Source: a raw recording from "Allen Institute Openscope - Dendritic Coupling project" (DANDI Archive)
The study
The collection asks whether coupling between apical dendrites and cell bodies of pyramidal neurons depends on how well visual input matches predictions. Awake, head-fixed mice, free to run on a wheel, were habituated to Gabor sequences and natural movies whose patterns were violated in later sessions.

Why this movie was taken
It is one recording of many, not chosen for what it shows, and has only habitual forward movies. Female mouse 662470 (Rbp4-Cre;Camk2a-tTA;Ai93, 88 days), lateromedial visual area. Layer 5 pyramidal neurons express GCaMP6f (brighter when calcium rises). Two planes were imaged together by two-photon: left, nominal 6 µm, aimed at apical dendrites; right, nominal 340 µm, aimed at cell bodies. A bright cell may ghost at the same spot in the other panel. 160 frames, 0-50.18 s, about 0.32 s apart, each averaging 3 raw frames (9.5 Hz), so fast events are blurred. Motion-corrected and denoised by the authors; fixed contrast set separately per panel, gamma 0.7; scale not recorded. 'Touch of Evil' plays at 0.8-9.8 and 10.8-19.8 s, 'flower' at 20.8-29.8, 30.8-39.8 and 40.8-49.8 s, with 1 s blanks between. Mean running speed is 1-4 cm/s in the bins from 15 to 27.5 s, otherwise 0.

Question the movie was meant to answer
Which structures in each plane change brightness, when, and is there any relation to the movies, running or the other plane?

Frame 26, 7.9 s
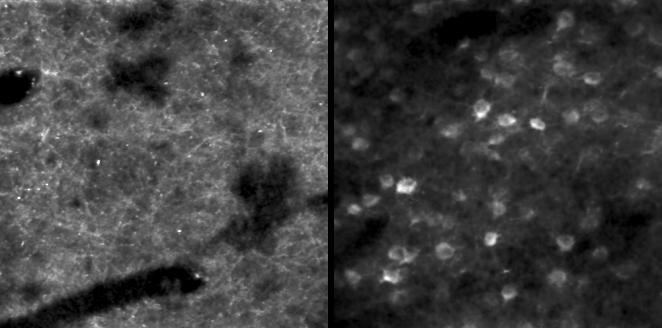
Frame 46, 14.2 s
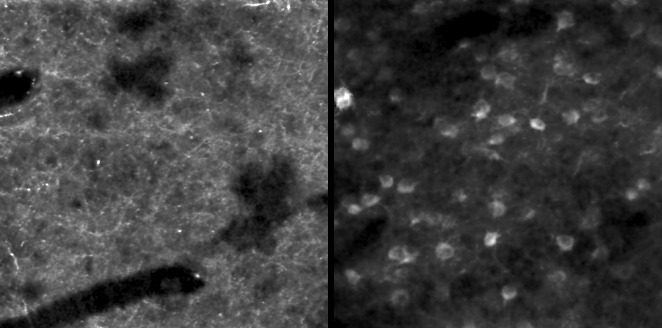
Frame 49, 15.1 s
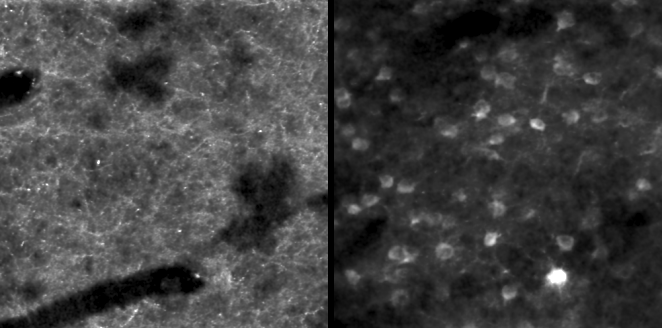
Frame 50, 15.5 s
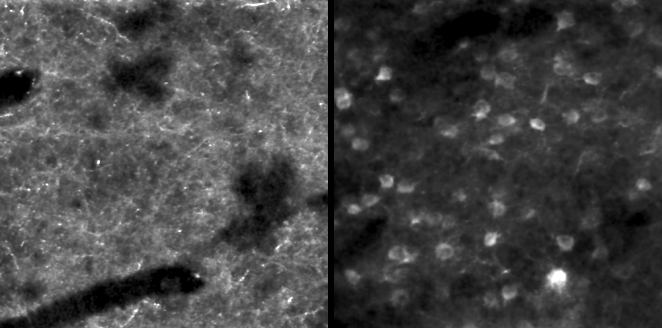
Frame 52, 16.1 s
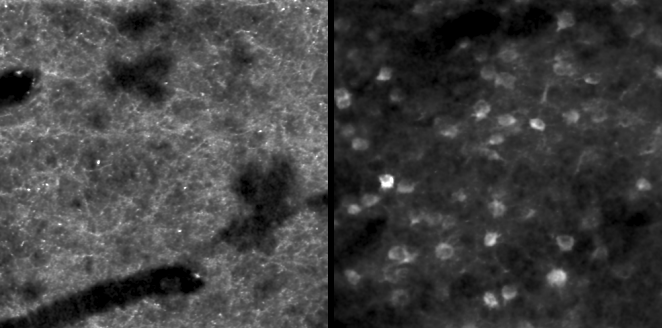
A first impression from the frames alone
One soma switches on about 5 s into three movie showings, including two different movies, and stays raised until about movie offset. The notes link this soma to 'flower' (25.6 and 35.7 s) but treat its 5.7 s burst separately. By position in the close-ups it is the same cell. It is dark at 4.4, 24.3 and 35.0 s and bright by 5.7, 25.6 and 35.7 s, at most 4.9, 4.8 and 4.9 s after the onsets at 0.8, 20.8 and 30.8 s. It re-brightens within each spell, is still lit at 9.8, 30.0 and 40.1 s, and is down by 11.4, 30.9 and 40.7 s. The movies differ, so a scene response alone does not explain it. Inference: its firing may depend on elapsed time in the trial, on a slow input that builds during any movie, or on luminance features the clips share. It is silent at this phase in the second 'Touch of Evil' (running) and in the third 'flower', so the effect is at best state-dependent, and three matches among dozens of cells could be chance.

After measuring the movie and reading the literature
Neuron lights at one delay within each session
A neuron in a mouse's visual cortex lit up 4.3 seconds into three of five film showings, covering two different clips, but 2.2 seconds into two of five showings three days earlier, so a fixed delay is ruled out, while scenes and a delay that changes from day to day both remain possible.

The decisive tests come first because they are missing: aligning the whole session to each clip, and looking at the clip frames. Without them the cause cannot be told.

What is seen: in the lateromedial visual area one layer 5 soma, T, rises from a flat baseline in 3 of 5 showings, 4.32, 4.26 and 4.32 s after the onset of 'Touch of Evil' 1, 'flower' 1 and 'flower' 2 (4.35-4.59 s at a higher threshold), and falls around or after offset. The footprint is the same each time (r 0.96-0.99). In 'Touch of Evil' it nearly returns to baseline between two bursts. The other two showings have no spell.

Three days earlier the same soma (footprint r 0.93) rises in 2 of 5 showings, both 'worms', at 2.20 and 2.15 s, and in none of three 'flower' showings. One fixed delay for every movie and day is therefore ruled out. 

It would be natural to conclude that T follows scenes, and sub-peaks inside the two flower spells do align (r 0.71, best of 13 shifts). Then the agreement of the two clips is a single coincidence, p about 0.06. But the comparison of clips is also a comparison of days, and within each session all of T's spells share one phase. A re-check made this more pointed: a neighbouring soma, N, rises with T at 4.3-4.5 s in the same three showings (weakly in two), and three days earlier at 2.1-2.4 s in both 'worms' showings and also in 'flower' 1, where T is silent. For N, 'flower' thus has a phase of 4.4 s on one day and 2.3 s on the other. That counts against scene-locking and for a time-in-trial signal whose delay differs between sessions, though it rests on two co-active cells, one noticed afterwards. Flower responses of 24 tracked cells do not match across days, and label permutations do not establish clip specificity.

I put scene responses with variable gain at about 45%, a session-dependent delay at about 30%, chance at about 18%. Running alone does not explain the silent showings. 

The nearest paper opened is PMC8397750: precisely timed episodes with gain varying over trials and weeks in mouse V1. What would be new is a phase shared across clips within a session. No paper on this dataset was found.

Denoising and averaging could blur onsets by a frame, and display saturation hides flower peak heights; neither would create the spells. The excerpting is the larger limit: 50 s of each session was seen. Claims cover T, in 5 of 10 movie showings, and N; no wider group.

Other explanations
1) A common signal at a fixed delay after onset within a session, with the delay differing between days or states (elapsed time or slow build-up): about 30%. For: T shares its phase in 3 of 3 spells in one session and 2 of 2 in the other; N follows, across two clips in each session, including flower 1 on the earlier day when T is silent, so N is not T's spill. Against: two cells that are co-active and not independent, N noticed afterwards and weak in two main showings; 5 of 10 showings give no T spell; no mechanism or state variable tested.
2) Same fixed delay in every movie and session: contradicted by 2.2 versus 4.3 s. About 2%.
3) Shared luminance, contrast or motion feature at 4.3 s: a scene response, counted in the 45%; clips not available.
4) Chance: three onsets within 0.32 s has p about 0.003 per cell before selection among about 40 active cells, and few showings. About 18%.
5) Artefact (overlap, ghost, motion, neuropil, averaging, denoising): about 5%. Single footprint and flat ring argue against; the left-panel trace at that spot follows T (r 0.91), as a ghost of T would. Authors' denoising and our three-frame averaging can blur or shift onsets by a frame, not create five separate spells.
Running alone does not explain silence: flower 3 is silent at 0 cm/s.

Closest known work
Nearest: PMC8397750 (opened by passages): mouse V1 cells give episodes at precise times in a Touch of Evil clip, with gain varying across trials and weeks. Same: precise onset, variable response. Differs: V1, one 30 s clip, short episodes (median 0.66 s). Left as new, if it holds: shared phase across clips within a session and a different phase on another day.
PMC10619982 (opened by passages): visual neurons have several movie-fields, 0.02-20 s across regions. Differs: electrode data; no cross-clip phase in the passages read.
PMC13496207 (opened by passages): elapsed-time ramping in visual and parietal cortex. Differs: brief stimuli at 0.5-2.5 s intervals, gradual ramps rather than an abrupt late onset.

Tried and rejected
Two overlapping cells and neuropil: rejected. Running as sole gate: rejected. 
Population tests, mixed: without T, main-movie trial correlations are -0.13 to 0.14. Circular-shift excess at zero lag: same clip p 0.030, 0.002, 0.004, 0.242 and different clip p 0.016, 0.014, 0.100, 0.018 in main, rec_15985372, rec_15985669, rec_15983714. Same-minus-different contrast favours clip specificity in none decisively: label permutations as large 3 of 10, 1 of 10, 4 of 30, 8 of 12. 
Search for cells with three first onsets within about a frame across clips: one each in main (p 0.081), rec_15985372 (p 0.033; this is N) and rec_15983714 (p 0.108), none in rec_15985669. At its threshold this search does not list T, so it fails its positive control and its counts are not used as evidence of absence. 
The footprint control of a check (r 0.82) included T's own variance and is not a valid control.

